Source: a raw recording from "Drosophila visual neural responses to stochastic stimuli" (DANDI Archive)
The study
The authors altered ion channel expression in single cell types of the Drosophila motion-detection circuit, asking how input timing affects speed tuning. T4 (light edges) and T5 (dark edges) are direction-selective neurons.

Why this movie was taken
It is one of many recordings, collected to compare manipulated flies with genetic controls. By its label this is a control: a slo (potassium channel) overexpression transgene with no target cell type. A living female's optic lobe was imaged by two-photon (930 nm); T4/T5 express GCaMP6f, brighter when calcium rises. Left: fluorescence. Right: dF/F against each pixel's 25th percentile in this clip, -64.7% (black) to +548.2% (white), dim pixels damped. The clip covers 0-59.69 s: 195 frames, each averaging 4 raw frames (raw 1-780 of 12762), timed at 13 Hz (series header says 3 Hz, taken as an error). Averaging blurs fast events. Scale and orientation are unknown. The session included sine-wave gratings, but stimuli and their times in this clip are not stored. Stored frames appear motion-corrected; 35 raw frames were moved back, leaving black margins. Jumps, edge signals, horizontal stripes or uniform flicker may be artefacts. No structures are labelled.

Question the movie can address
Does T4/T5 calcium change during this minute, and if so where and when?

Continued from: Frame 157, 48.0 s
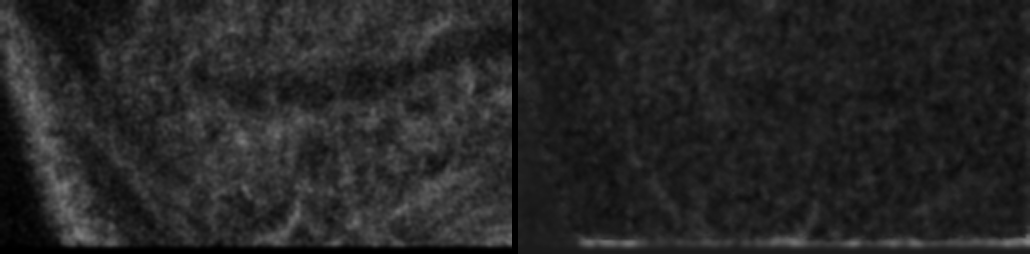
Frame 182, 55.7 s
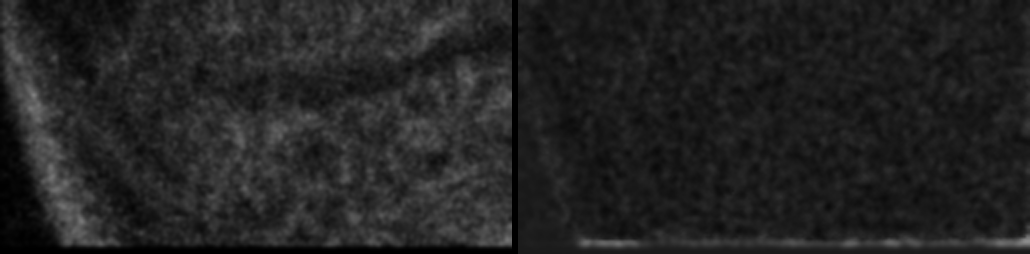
The T4/T5 processes give one weak, slow response and then stay near rest, with no fifth strong episode by 55.7 s. Two upright neurites, in the places where neurites lit up during the fourth episode, brighten from about 48.6 s to roughly 35–45% above rest by 49.2 s, with a short oblique process farther out. By 50.5 s the outer neurite and oblique process have lost most of their dF/F signal, while the inner neurite stays weakly raised, with faint signal continuing obliquely across the dim band. By 51.1 s the inner one is near baseline, and by 51.7 s both are, though the outer one is still traceable in fluorescence.

That fading in place, beside a dark gap that persists and with the tissue steady, favours a small calcium rise being cleared over a change of focus. No arbor flares with these neurites, unlike in the fourth episode, so the drive was probably weaker or reached few cells.

The later quiet is real at this sampling: no neurite group stands out at any moment from 52 to 55.7 s, and the dense strip stays flat. Events too weak or brief to survive averaging could still be missed.

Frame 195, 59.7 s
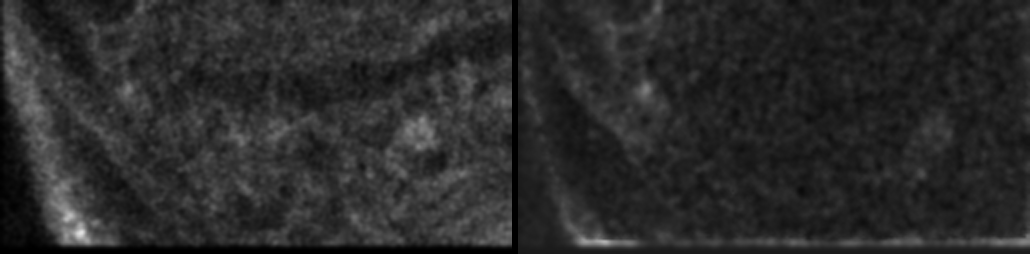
The T4/T5 processes leave rest again in a weaker, more scattered calcium rise, after staying quiet through 56.9 s. It begins at 57.2–57.5 s with the dense strip and its fibre. By 57.8 s an oblique row of patches and a hooked process below it are bright too, far apart, so one source passing between neighbours does not explain this onset well. The strip rises about 50% along almost its whole length and holds this through 58.5 s, without the travelling peak of the first and third episodes. The outermost cluster doubles in brightness in place at 57.8 s, favouring calcium entry there, and remains weakly raised to the end.

By 58.2 s a spot appears between the hook and the row; by 59.1 s most groups have faded. The tissue hardly moves, so focus is a lesser cause. At 59.7 s a small group near the strip, around the dim band's inner end, and the strip's far end rise modestly; the clip ends before their fate is clear.

Over this minute calcium changes in brief, local waves running in either direction, with two of them also sweeping the strip. Their match in other control flies points to a shared visual stimulus, but without stimulus times direction selectivity and speed tuning cannot be measured.

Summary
T4 and T5 dendrites compare excitatory and inhibitory inputs arriving with different delays from neighbouring points in visual space. Motion in the preferred direction depolarises them, calcium enters, and GCaMP6f brightens. In this control, most neurites stayed near rest all minute, while small groups became active in brief waves. After one small spot peaking at 1.5 s and a local flare at 8.9–10.2 s, strong activity passed outward, away from the dense strip, at about 11.4–13.5 s and 23.7–25.8 s. It ran inward at 32.6–34.8 s and 44.9–47.4 s, crossing neighbouring processes within about 2–2.5 s. In the first and third waves a second peak ran along the strip, up to about 275% above rest, and reversed its course between them; the strip stayed silent in the second and fourth. Slower or weaker rises occurred at 36.6–39, 41.2–45, 48.6–51 and 57.2–59.7 s. Three other control flies show the same order of outward, outward, inward, inward waves within about 0.6 s of these times. A shared visual stimulus therefore probably drove retinotopic neighbours in turn, although its identity is not recorded.

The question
Yes: T4/T5 calcium changes, in brief local waves rather than across the tissue at once. They travel through processes on both sides of the dim band and, in two cases, along the dense strip. The best evidence is 44.9–47.4 s, when neurites rise and fade at fixed positions while the strip and band hold still. The tissue moved during the first three waves, which distorts single steps. However, jumps in the second left the strip unbrightened, and two other control flies show the same waves with almost no movement, so displacement is not the cause. Two other controls in the set do not show this sequence, so it depends on the fly or the imaged plane. Part of the 41.2–45 s signal touches the image margin. Without stimulus times or a manipulated fly, direction selectivity, speed tuning and any slo effect cannot be judged.

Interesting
1. Outward and inward waves use different, neighbouring sheets: the inward ones hug the dim band, the outward ones lie deeper. The activity maps of same-direction waves correlate at about 0.5–0.7, those of opposite waves at about zero, and two other controls show a similar separation. This fits lobula plate layers, each receiving axons of one T4/T5 subtype with one preferred direction [PMC7240302]. Confidence is high for the separation and moderate for its cause. Known stimulus directions and a layer marker would test it.

2. The strip joins only the first and third waves. It may be a dendritic layer of one cell class, T4 in medulla layer 10 or T5 in lobula layer 1, answering edges of one contrast [PMC7240302]. Another T4/T5 study opens its recordings with light and dark edges moving in four directions [PMC13211874], and a similar sequence here would explain the pattern. Confidence is high for the selectivity of the strip in this clip and low for its identity. Stimulus logs, or lines labelling T4 or T5 alone, would decide it.

3. Neurites brighten with adjoining arbors at 45.5–46.5 s, and processes across the dim band outlast the near side at 47.1 s. Calcium may rise throughout single cells, with two layers driven at a lag. Confidence is moderate for the pairing and low for the lag. Sparse labelling and faster volumetric imaging could establish the connections.

